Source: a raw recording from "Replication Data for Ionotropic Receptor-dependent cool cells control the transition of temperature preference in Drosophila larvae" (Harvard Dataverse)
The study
The authors ask whether cool-sensing neurons contribute to temperature preference at different stages of Drosophila larval life, using behaviour, immunostaining, optogenetics and calcium imaging.

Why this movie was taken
It is one of 21 recordings made to measure calcium in dorsal organ cool cells (DOCCs) at 72 and 120 h after egg laying. This live larva is 120 h old (late third instar), its head held in PBS between slide and coverslip. Ir21a-Gal4 drives GCaMP6m in DOCCs: three neurons per side, each with a dendrite bulb; not all need be in view, and no label marks them. Grey is GCaMP6m fluorescence (brighter = more calcium) plus background, probably autofluorescence. Single panel; maximum projections of confocal z-stacks; 0.298 µm/pixel; 87 frames, 2.35 s apart, 0 to 201.9 s. Nominal protocol: about 26 °C for 30 s, then gradual cooling towards 14 °C at 30-60, 90-120 and 150-180 s (about frames 14-27, 39-52, 65-78), each followed by rewarming. This recording's temperature trace is unknown; times may be off by several seconds. Fixed contrast, slight blur, no motion correction: movement and focus shifts can also change brightness.

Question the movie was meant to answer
Does fluorescence in the labelled cells change over the temperature cycles and, if so, when and by how much?

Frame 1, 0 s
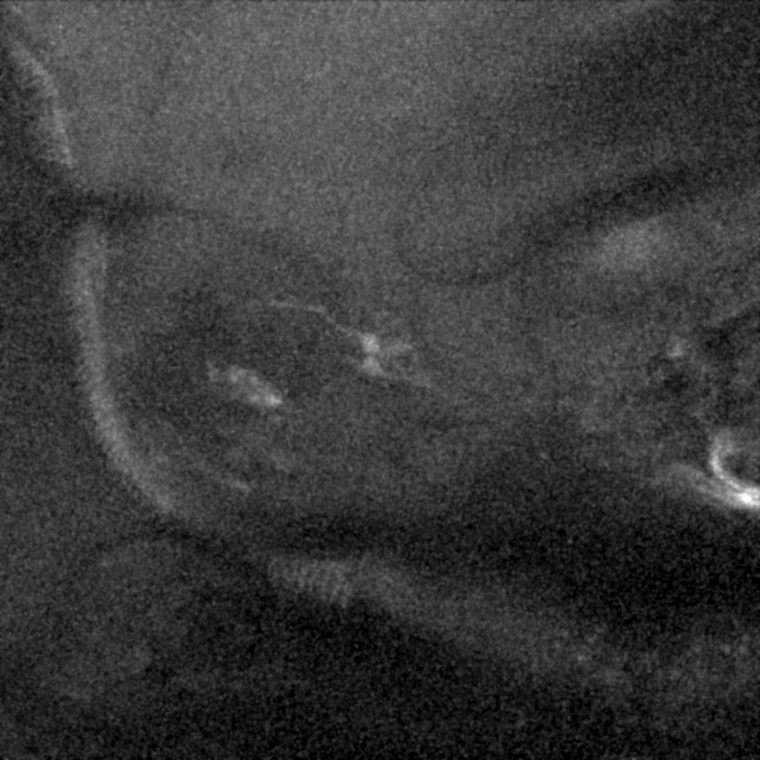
The dorsal organ cool cells (DOCCs) are the larva's peripheral cool sensors, three neurons on each side of the head. Each sends a dendrite with a bulb-like ending toward the dorsal organ and an axon to the brain. Earlier work shows that the ionotropic receptors Ir21a, Ir25a and Ir93a are needed for their cool response: calcium rises on cooling and falls on warming (PMC4851551, PMC5052030). The three cells are not identical: two A-type cells respond fast and together, and are activated at about 32 °C on a cooling ramp, whereas one slower B-type cell is activated at about 26 °C (PMC11459462). The three cycles test whether the cells still respond in the late third instar, and how repeatably.

The larva should now be in the initial warm hold, near 26 °C, so its DOCCs should be near a steady level, though the A-type cells may already be partly active. The best candidates for labelled neurons are two small adjoining spots in the head tissue, joined to a fine, neurite-like process. They are only modestly brighter than their surroundings, consistent with fairly low calcium, though one frame cannot establish a baseline. An elongated patch nearby could be another labelled part, but I cannot tell somata from dendrite bulbs here. The brightest structure, a curved band deeper in the head, looks more like autofluorescent cuticle or mouthpart than a neuron, so its brightness probably does not report calcium.

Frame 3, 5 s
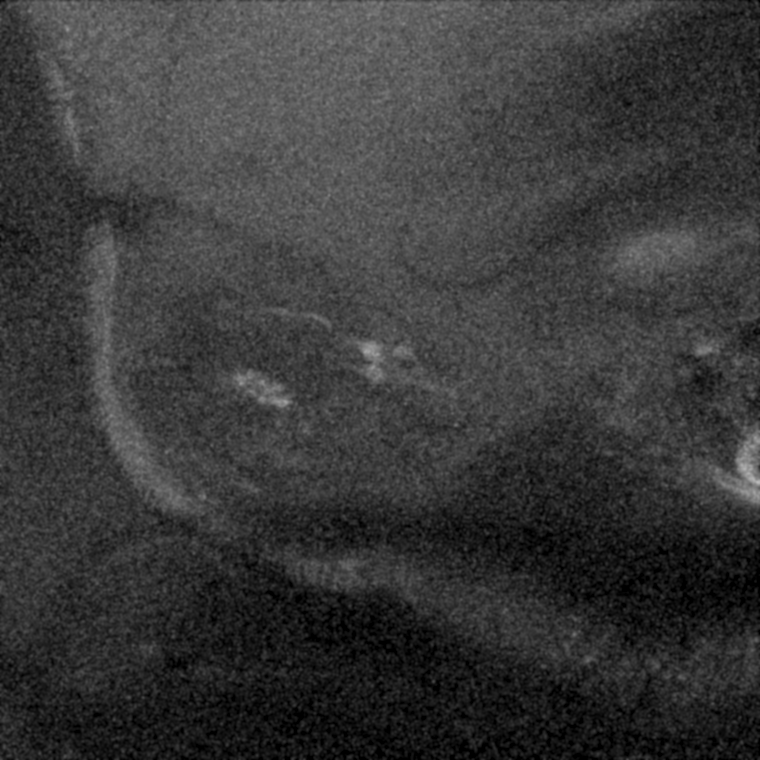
The DOCCs show no clear calcium change, as expected if the larva is still in its warm hold. The two candidate spots stay about as bright relative to nearby tissue, and a fainter third spot beside them is now easier to separate. Three small bodies would fit the three DOCCs on one side, but the third was already faintly present and its clarity may come from a shift in focus, so this is only a guess.

What did change is the head itself: between 2 and 5 s the front margin, the elongated patch and the deep bright structure all moved inward, while the candidate spots moved less than 2 µm, and sideways rather than inward. This uneven displacement suggests that the restrained larva is partly retracting its head, probably by muscle contraction, and bending tissue around the sensory cells. The fine process now looks broken near the spots, most likely because part of it left focus. The patch's slight change in shape and brightness is equally poor evidence for a calcium signal.

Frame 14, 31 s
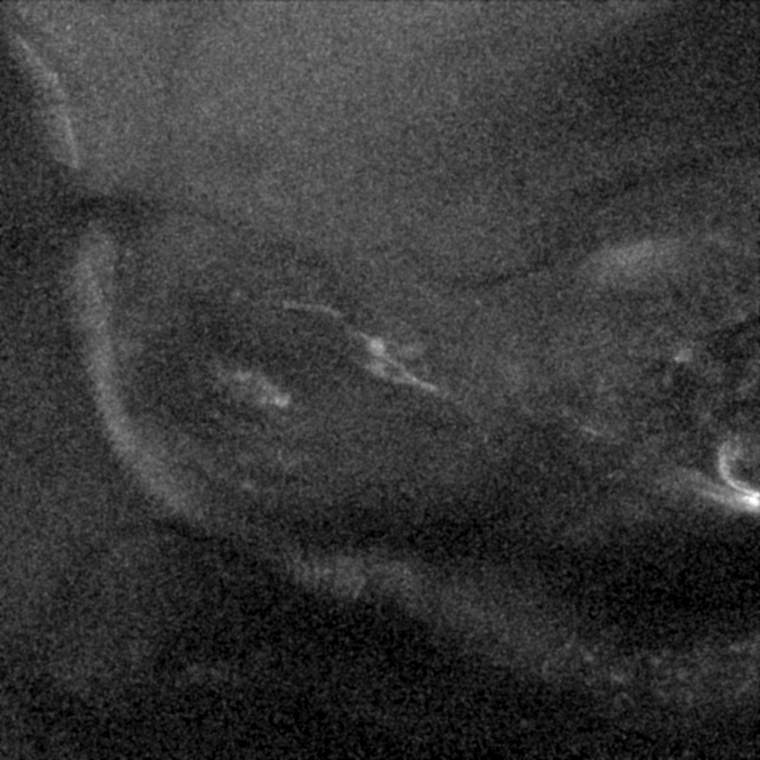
The DOCC somata still show no convincing calcium rise as the nominal warm hold ends, but their axons may be showing the first sign of one. The candidate spots held a steady brightness through 28 s. At 31 s the nearer spot is only about a tenth brighter and its partner is unchanged, yet a process running from them deeper into the head, faint until now, becomes more than twice as bright and sharp. A first calcium increase is possible if cooling has just begun, especially as each image gathers slices over about two seconds and may catch some depths later than others. A process tilting into focus is the alternative: the elongated patch changes slightly in form, although the tissue moves less than 1 µm in these last seconds.

The spots now have processes on opposite sides, one toward the front of the head and one deeper. That fits bipolar sensory neurons, with a dendrite forward and an axon toward the brain, and makes the spots more likely to be somata, though this remains unproven.

Meanwhile the deep bright structure shifted stepwise toward the front, and the front margin moved slightly outward and blurred by 31 s, suggesting that the earlier retraction is relaxing.

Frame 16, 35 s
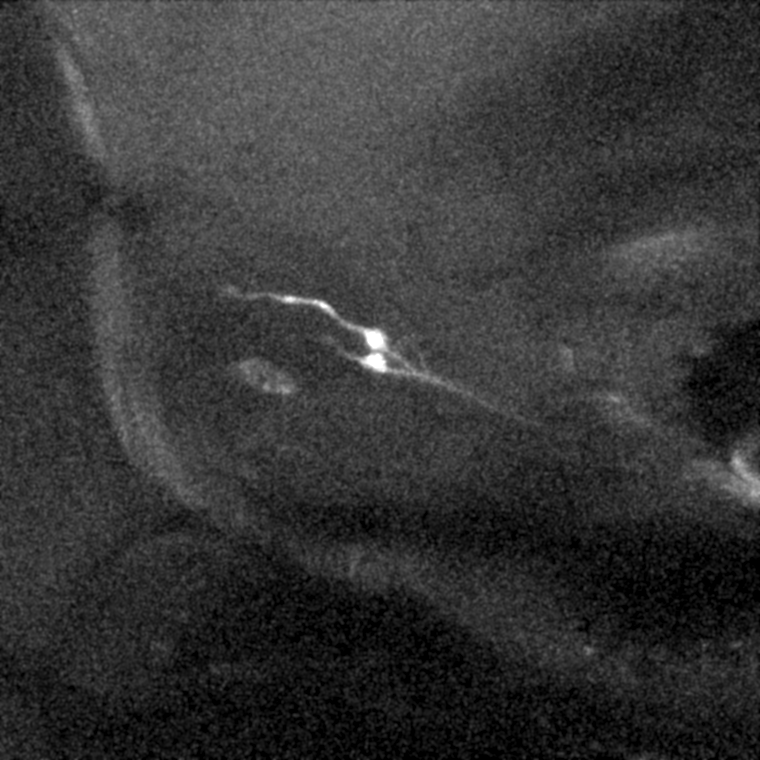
The DOCCs are now firing up a strong calcium response, timed as expected if the first cooling ramp has begun, though the actual temperature is unknown. Both adjoining cells brighten abruptly between 31 and 33 s, to at least 2.6 and 3.5 times their warm-hold level, while surrounding tissue hardly moves. By 35 s both bodies are at display saturation, so these are lower limits. The simultaneous start suits a pair of A-type cells (PMC11459462). Probably the Ir receptors depolarise the dendrites and voltage-gated channels add calcium in the somata.

The forward process brightens too, and the partner cell's shorter one becomes clear. Fine processes from both converge as they run deeper, strengthening the reading of bipolar neurons with dendrites forward and axons toward the brain. The faint third spot shows no clear matching rise.

The elongated patch sharpens without brightening similarly, so it is probably not a responding DOCC part, and the axon brightening at 31 s was probably the start of this response. The head begins to retract between 33 and 35 s, after the main jump, so movement is unlikely to explain it.

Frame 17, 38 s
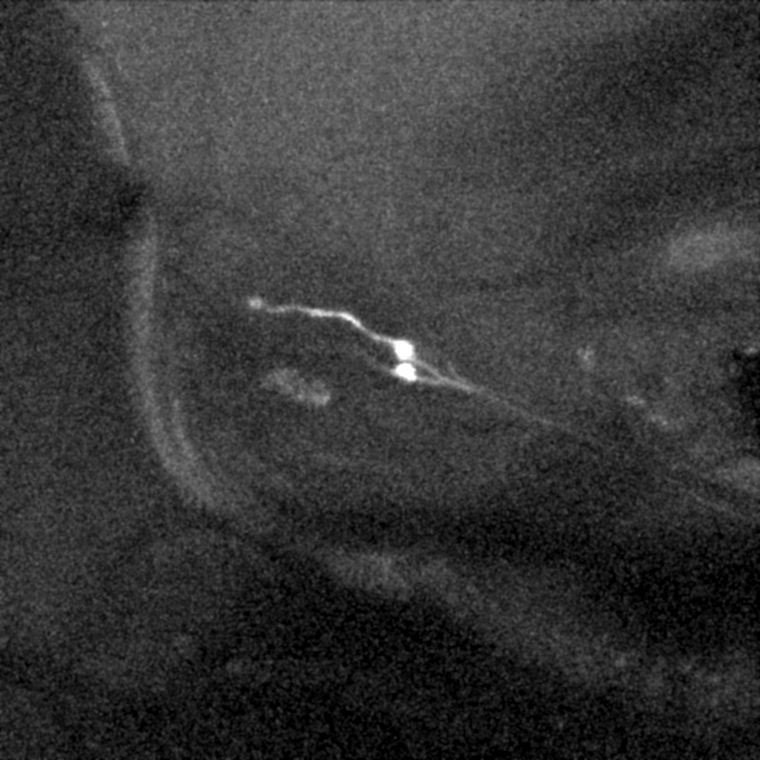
The DOCCs are holding their high calcium a few seconds into the nominal cooling ramp. Both cell bodies stay at display saturation, so I cannot tell whether calcium is still climbing or has levelled off. Sustained signal would fit continued Ir-receptor drive while the temperature falls, although GCaMP6m's slow decay would also hide a brief dip.

The upper cell's forward process now clearly ends in a small round swelling, only hinted at by 35 s. This is probably a dendrite bulb, and it makes the two saturated bodies somata with much more confidence. The bulb's brightening could be calcium at the sensory ending, or the tip moving into focus.

The larva retracts its head abruptly, by about 10 µm in one frame, this time carrying the cells, the patch and the front margin inward together, while the deep bright structure largely leaves view. The strong calcium signal was already present, so this movement did not create it. The partner's dendrite fades although its soma stays bright, so a focus change is more likely than a calcium fall. The converging axons remain visible.

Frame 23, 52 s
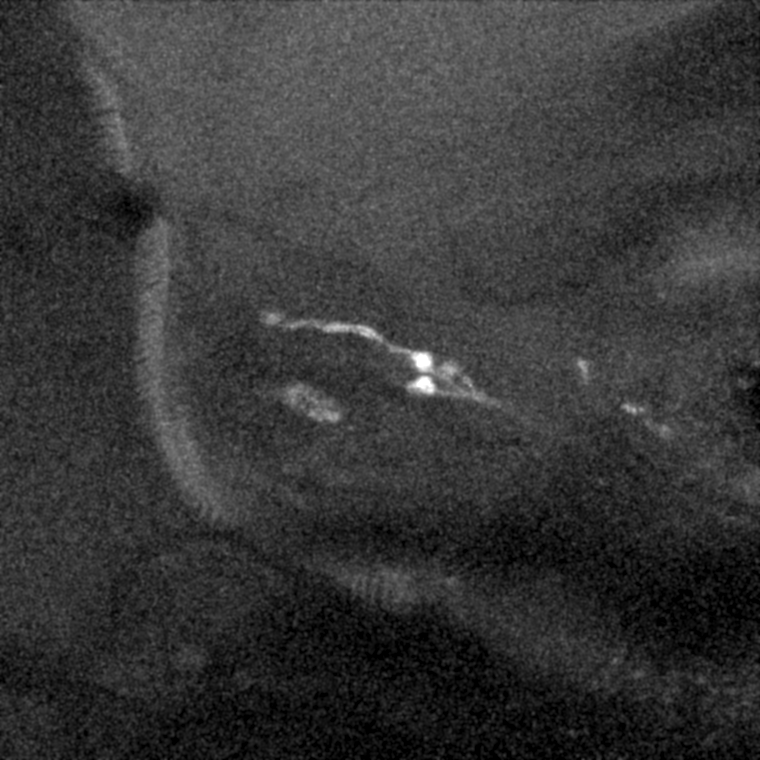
The DOCCs keep their calcium high through most of the nominal cooling ramp, with at most a gentle sag. Both somata stay at display saturation, but their saturated cores shrink steadily from about 40 s and are roughly 40% smaller by 52 s. The axons hold their brightness, and so does the elongated patch, so a modest calcium fall in the somata, from adaptation or a slowing ramp, is plausible but small. The upper dendrite looks dimmer and smeared at 52 s, partly because the tissue jumps slightly in that frame.

A fainter round body behind the upper soma emerges from about 40 s, with a fine process running toward the shared axon path. It is probably the third DOCC, and it brightens slowly, by roughly three quarters between 42 and 52 s, while its partners sag. A slower cell would fit the known B-type DOCC, but that cell usually lies foremost in the ganglion (PMC11459462) and this one lies behind the others, so its identity is open; it may also be partly out of focus.

The head retracts a little more until about 42 s, then stays nearly still, so the sustained signal does not depend on continuing movement.

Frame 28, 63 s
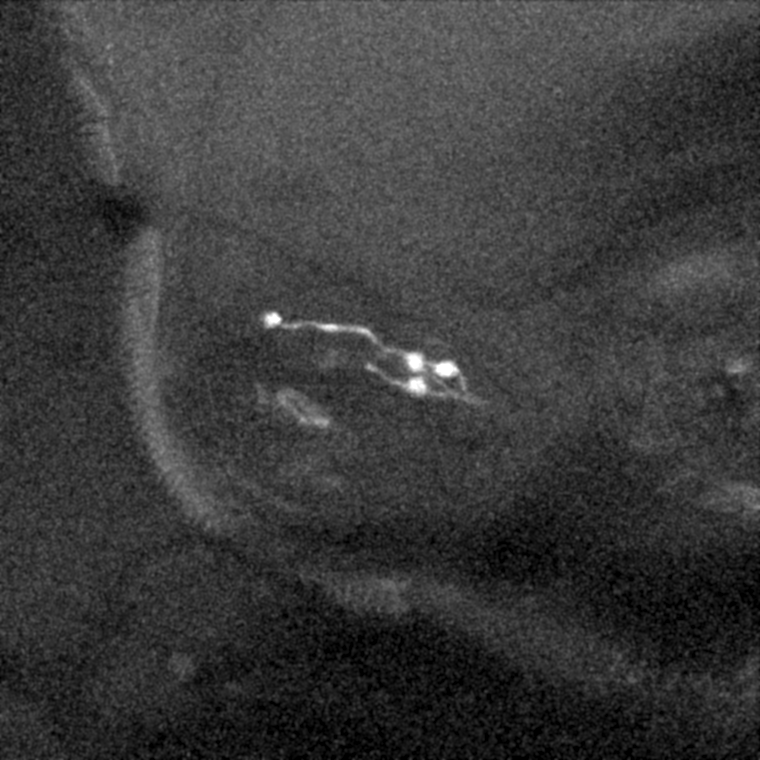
The DOCCs show no common calcium fall by 63 s, although the nominal protocol has just turned to rewarming; the first two somata stay near saturation with only slight dimming. GCaMP6m's slow decay, or a temperature lag, could hide an early drop.

The third cell, which had been brightening slowly, nearly doubles between 56 and 59 s and is close to saturation from then on. The dendrite bulb brightens with it, reaching saturation at 61 s. The third cell thus peaks about 26 s after its partners. A slow B-type DOCC is known (PMC11459462), and in two younger larvae of the same experiment a third cell also lit up after the first pair, but by about 15 s at most. The longer delay here coincides with a focus shift: the partner's dendrite reappears, the bright streaks deeper in the head vanish and the elongated patch changes shape at about the same time. The gradual climb favours some real late recruitment, while the final jump may be largely focus.

The third body and its axon complete a convincing three-neuron cluster, although which soma owns the bright bulb is uncertain.

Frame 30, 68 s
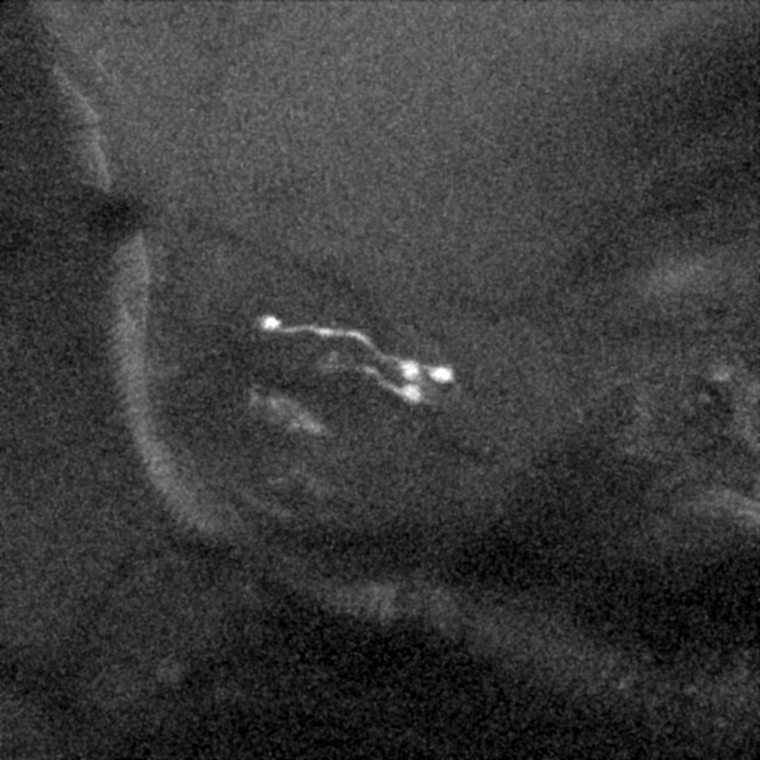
The DOCCs still hold high calcium several seconds into the nominal rewarming, but one of them is starting to let go. The lower front soma falls steadily, by about 15% from 63 to 68 s, and its partner leaves saturation only at 68 s; the third soma and the dendrite bulb stay near saturation. Warming should remove the Ir-receptor drive. The persistence could mean that the tissue is only now beginning to warm, that calcium is cleared slowly, or that GCaMP6m and display saturation hide an early decline in the other cells.

The axons fade progressively from 63 s and are almost gone by 68 s, while the partner's dendrite can be followed farther forward, toward a faint blob that was already present at 63 s. Opposite changes at the two ends of the cells suggest tissue tilting through focus rather than calcium leaving the axons. The blob may be the partner's dendrite bulb, though it is far dimmer than the first. The head supports this reading: its front margin moves outward by about 3 to 4 µm across this interval and the cells shift with it, so the retraction is probably relaxing.

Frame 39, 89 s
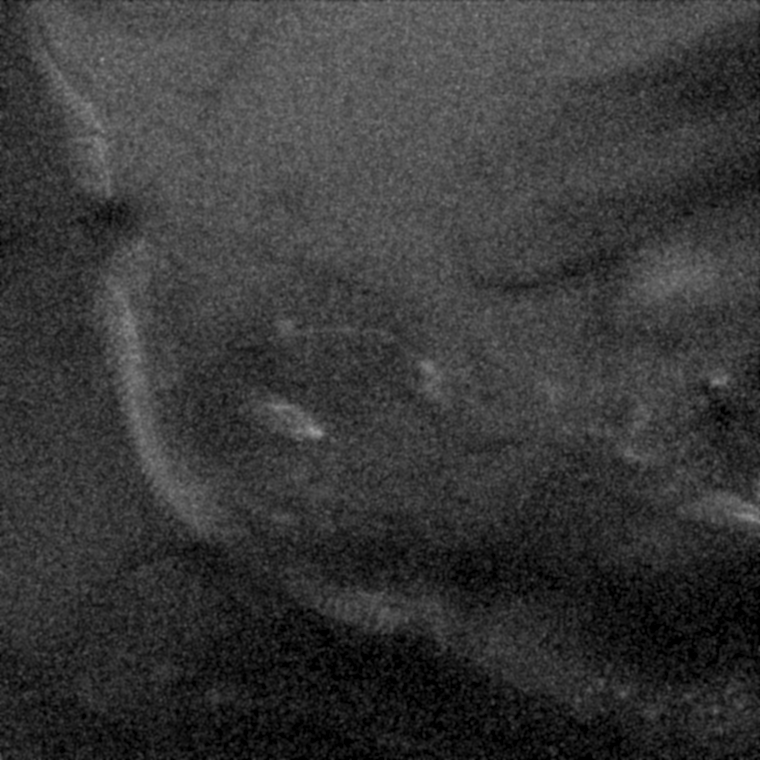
The DOCCs are now returning toward a quieter state: calcium falls through the whole cluster during the nominal rewarming, as expected if warming shuts off the Ir-receptor drive and the cells pump calcium out. The lower front soma, already declining, reaches half at about 71 s, the third soma at 72 s and the upper soma at 73-74 s, so the three fall almost together. All are faint by 80-82 s, and the front pair ends clearly below its initial warm-hold level. The elongated patch keeps its brightness, so a general loss of signal is unlikely.

Most of each somatic fall takes 8 to 10 s, far slower than the onset; gradual warming, calcium clearance and GCaMP6m decay could all contribute. It starts several seconds after the nominal turn, which fits a temperature lag.

The dendrite bulb outlasts the somata: it reaches half only at about 82 s, stays distinct until 87 s and nearly vanishes by 89 s. Its calcium may clear more slowly; in another 120 h larva of this experiment a bulb also outlasted its soma, by a few seconds. Here the cells drift about 5 µm inward between 75 and 89 s while the front margin barely moves, so focus probably contributes to the last drop.

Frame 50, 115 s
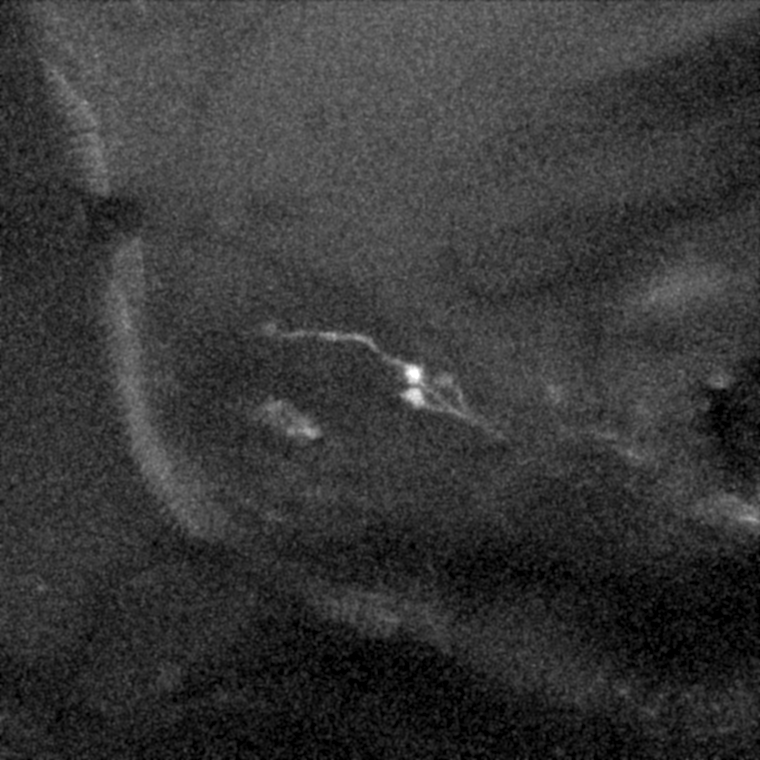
The DOCCs respond a second time, so their cool response recovers after rewarming and repeats about a minute after the first. The axons begin to brighten at 92 s, and by 94 s, just after the nominal start of the second cooling, calcium has jumped in both front somata and the upper dendrite. The lower soma is dimmer than its partner at 94 s but matches it by 96 s, a lag no longer than one image stack, so the depths may simply have been sampled at different moments. The pair then diverge: the upper soma stays near saturation, while the lower one sags by about a quarter between 101 and 115 s although cooling should still be under way. Adaptation is the likely cause, since the elongated patch hardly changes and the cells drift only slowly toward the front.

The third soma emerges from about 99 s as a dim body with a fine, resolved process, as in the first cooling. Its repeated weakness while that process is sharp makes a weaker or delayed response more plausible, though focus could still contribute. The dendrite bulb stays faint although its shaft is bright, probably because it lies partly out of focus; in another 120 h larva the bulb followed its soma within a few seconds.

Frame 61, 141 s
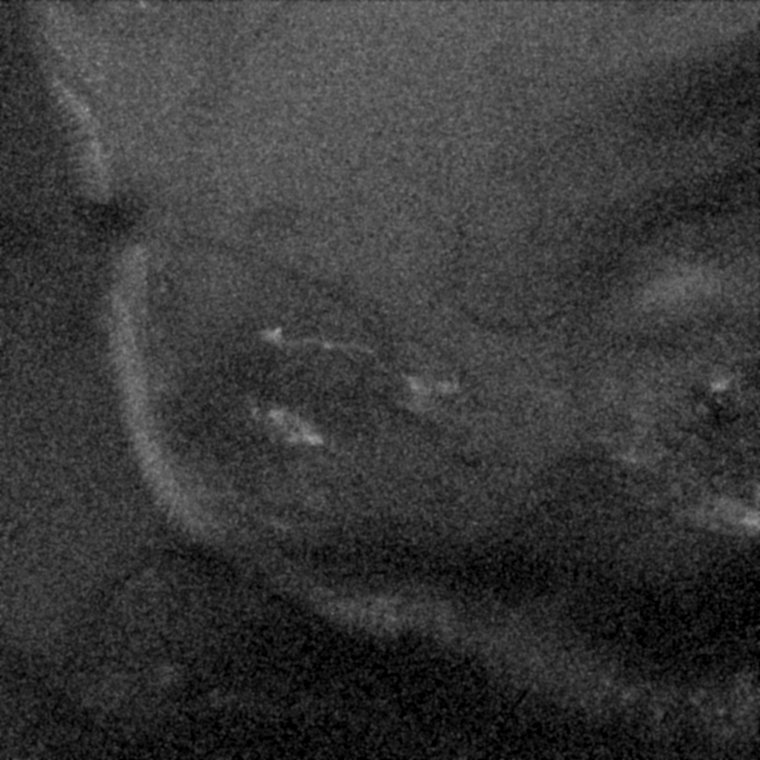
The DOCCs finish their second response and return toward rest, so calcium has now risen and fallen with two nominal cooling-rewarming cycles. The front two somata are already dimmer by 127 s, the third drops between 127 and 131 s, and all are faint by 141 s. The unfaded elongated patch argues against general signal loss. As before, the fall starts several seconds after the nominal turn and takes over ten seconds, fitting a temperature lag, loss of Ir-receptor drive, calcium clearance and GCaMP6m decay. The dendrite bulb again outlasts the somata, weakening focus as the whole explanation.

Before this, between 115 and 120 s, the third soma brightens sharply and the bulb begins to brighten, at nearly the same phase as in the first cycle. A delayed response is possible, but the deeper axons again fade as the partner's dendrite appears. The preparation may therefore shift focus with temperature, so repeated timing alone cannot establish a late-responding cell.

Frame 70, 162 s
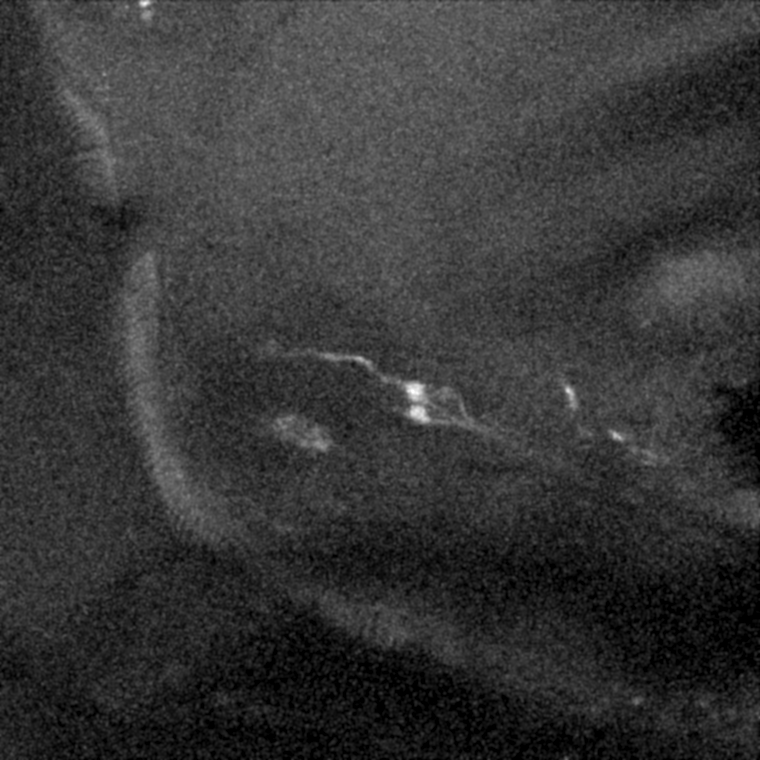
The DOCCs respond a third time, so their cool response still recovers and repeats in the late third instar. Both front somata are barely visible through 153 s, just after the nominal start of the third cooling. By 155 s calcium has risen in the upper soma and the axons, and by 157 s in the lower soma too; that lag, as in the second cycle, is no longer than one image stack, so it does not establish a slower cell. The response now peaks below display saturation in both cells and is already easing by 162 s, so it is weaker than the first two. Adaptation or fatigue of the cells could explain this, but indicator bleaching or a changed focal depth could too.

The third soma is again only a dim ring with a fine arching process, so its early weakness has now recurred in all three cycles.

Tissue shifts first: by 148-150 s the dendrite bulb fades and bright streaks appear deeper in the head while the DOCCs stay dim. When the axons light up they run on a separate course from these streaks, so the streaks are probably not DOCC axons and mark a cycle-linked focus shift, which may also hide the third soma and the bulb. The elongated patch does not brighten, however, and the front margin retracts, by about 3 µm, only after 157 s, so movement alone is unlikely to explain the response.

